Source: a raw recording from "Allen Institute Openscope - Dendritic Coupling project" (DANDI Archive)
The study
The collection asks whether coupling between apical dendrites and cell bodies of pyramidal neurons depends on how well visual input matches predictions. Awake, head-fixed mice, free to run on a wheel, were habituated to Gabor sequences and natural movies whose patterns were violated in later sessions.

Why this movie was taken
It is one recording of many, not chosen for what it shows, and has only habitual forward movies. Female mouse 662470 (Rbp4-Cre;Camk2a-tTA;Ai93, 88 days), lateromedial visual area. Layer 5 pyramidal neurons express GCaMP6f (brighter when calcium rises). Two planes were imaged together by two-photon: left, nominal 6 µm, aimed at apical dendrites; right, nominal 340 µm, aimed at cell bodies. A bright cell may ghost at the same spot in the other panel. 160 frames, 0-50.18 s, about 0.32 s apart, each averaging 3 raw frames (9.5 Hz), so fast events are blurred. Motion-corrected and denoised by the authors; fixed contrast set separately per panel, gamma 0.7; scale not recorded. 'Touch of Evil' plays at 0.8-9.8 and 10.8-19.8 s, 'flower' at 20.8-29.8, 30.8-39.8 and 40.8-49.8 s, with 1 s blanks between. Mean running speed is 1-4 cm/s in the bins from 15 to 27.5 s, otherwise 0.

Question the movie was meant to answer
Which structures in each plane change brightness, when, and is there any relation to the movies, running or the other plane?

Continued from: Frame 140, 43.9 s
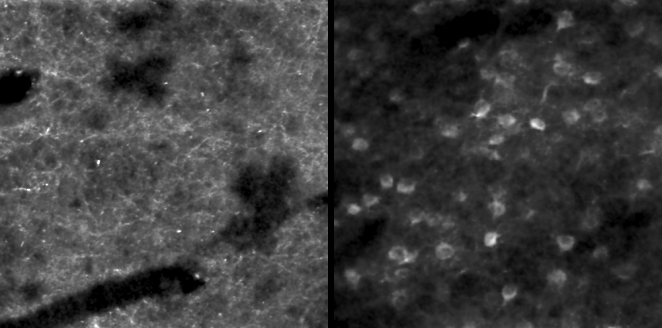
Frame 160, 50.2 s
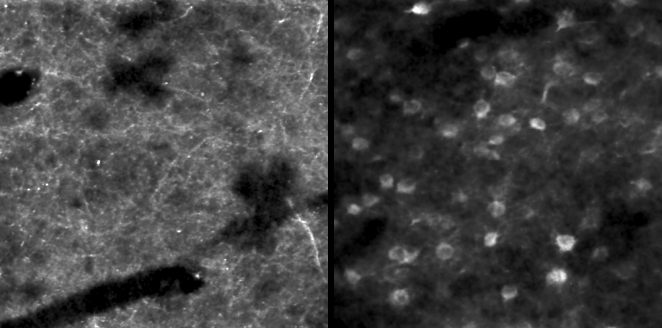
Layer 5 calcium stays episodic and selective to the end. The two short superficial branches and the beaded one fire together again at 44.5 s, as the soma with the sideways process brightens, and are back by 45.4 s. This fifth spell of pairing since 13.3 s makes a shared cell more likely, though cells sharing an input remain possible.

At 47.0 s one clustered soma peaks and an edge soma flares, with only weak superficial signals. At 48.0 to 48.3 s branches near the upper margin and around the oval gap light up, and a soma cut off by the deep plane's upper edge brightens on the same two frames. It could be their parent, but it had a smaller rise at 10.7 s without them. The branches are lost by 48.6 s, the soma more slowly.

Across movie offset at 49.8 s, an edge soma that began rising at 49.5 s and a second soma are bright by 49.9 s; a few others follow. Only at 50.2 s do a long dendrite beyond the vessel and marginal branches light up. The mouse is still, so running is not needed. An offset response is possible for the dendrites, since a wide superficial event also followed the offset at 19.8 s, but different branches dominated then and other offsets had none.

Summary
Layer 5 pyramidal neurons collect input on basal and apical tuft dendrites, and spikes can link these compartments; GCaMP6f reports the calcium that enters each. Here activity was sparse and episodic. Single somata burst in turn for fractions of a second to a few seconds, while most held steady. Superficial dendrites lit as single tuft-like groups, as at 3.8 s, and as wider events at 15.5, 16.7 and 20.5 s. Several groups recurred with the same deep soma. Two short branches and a beaded one fired in five spells (13.3, 32.8, 39.1, 41.3–42.9 and 44.5 s) with a bright patch and sideways process on one soma. Branches below the large vessel flashed at 29.0–29.4 and 38.2–38.8 s with one bursting soma, and part of the 16.7 s wave returned at 39.4–39.8 s as the same soma flared. Strong somatic bursts at 24.3–25.6 s came with quiet superficial dendrites. Both planes were nearly quiet around 35.0 s. Between events, clearance returned calcium toward the resting level.

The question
Partly answered. Which structures changed, and when, is clear. No consistent population response to movie onset or offset appeared. Wide dendritic events followed two of five offsets, at 20.5 and 50.2 s, with mostly different branches. A few somata fired at matching points of a repeated movie (2.2 and 12.3 s; 25.6 and 35.7 s), but the second group was silent in the third 'flower' showing and one cell of the first also fired in a blank, so visual drive is unproven.

Superficial calcium was more widespread in running bins: half of those frames were widely lit against about an eighth at rest, and the events at 15.5, 16.7 and 20.5 s all fell there. Two companion recordings, one from this mouse and one from another, showed the same bias. With one bout here this is an association, and strong single-group events at 3.8, 32.8 and 38.5 s show running is unnecessary.

Soma and dendrites often fired together, and recurrence makes chance less likely, but without traced trunks coupling within a cell is unproven. In V1 layer 5, coupling is strong but asymmetric: nearly all tuft events reach the soma, about 40% of somatic events fade before the tuft, and neither running nor visual stimulation changes this [PMC6974354]. The pattern here is compatible.

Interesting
First, the group of branches that fired in five spells is paired with the bright patch, not with bursts of the ring it touches (2.5, 7.9 and 10.7 s), so the patch may be an overlapping second cell. I am fairly confident the branches and patch are related, less so that they are one cell. A z-stack tracing the trunk, or stimulating that cell alone, would test this.

Second, the branches below the vessel scale with their soma's burst. Judged by its unsaturated ghost, the burst is smallest near 49.9 s, larger at 15.1 s, larger again at 29.4 s and largest at 38.8 s; the branches are near rest at the first two, clear at the third and brightest at the last. That would fit calcium invading the tuft only with strong bursts. Confidence is moderate, from four bursts. Somatic recording with imaging of the traced tuft would decide. The wide event at 20.5 s had no somatic partner, probably because its somata lay outside the field.

Third, one compact soma in the lower middle of the deep plane looks bright at 0.0, 15.1, 20.2, 35.0 and 50.2 s, without a clear dark nucleus. It saturated at 2.8–3.2 s and returned to the same raised level, so it responds from a high floor. I favour high expression over steady firing, with low confidence. Cell-attached recording and a calcium-independent image of GCaMP would separate these.

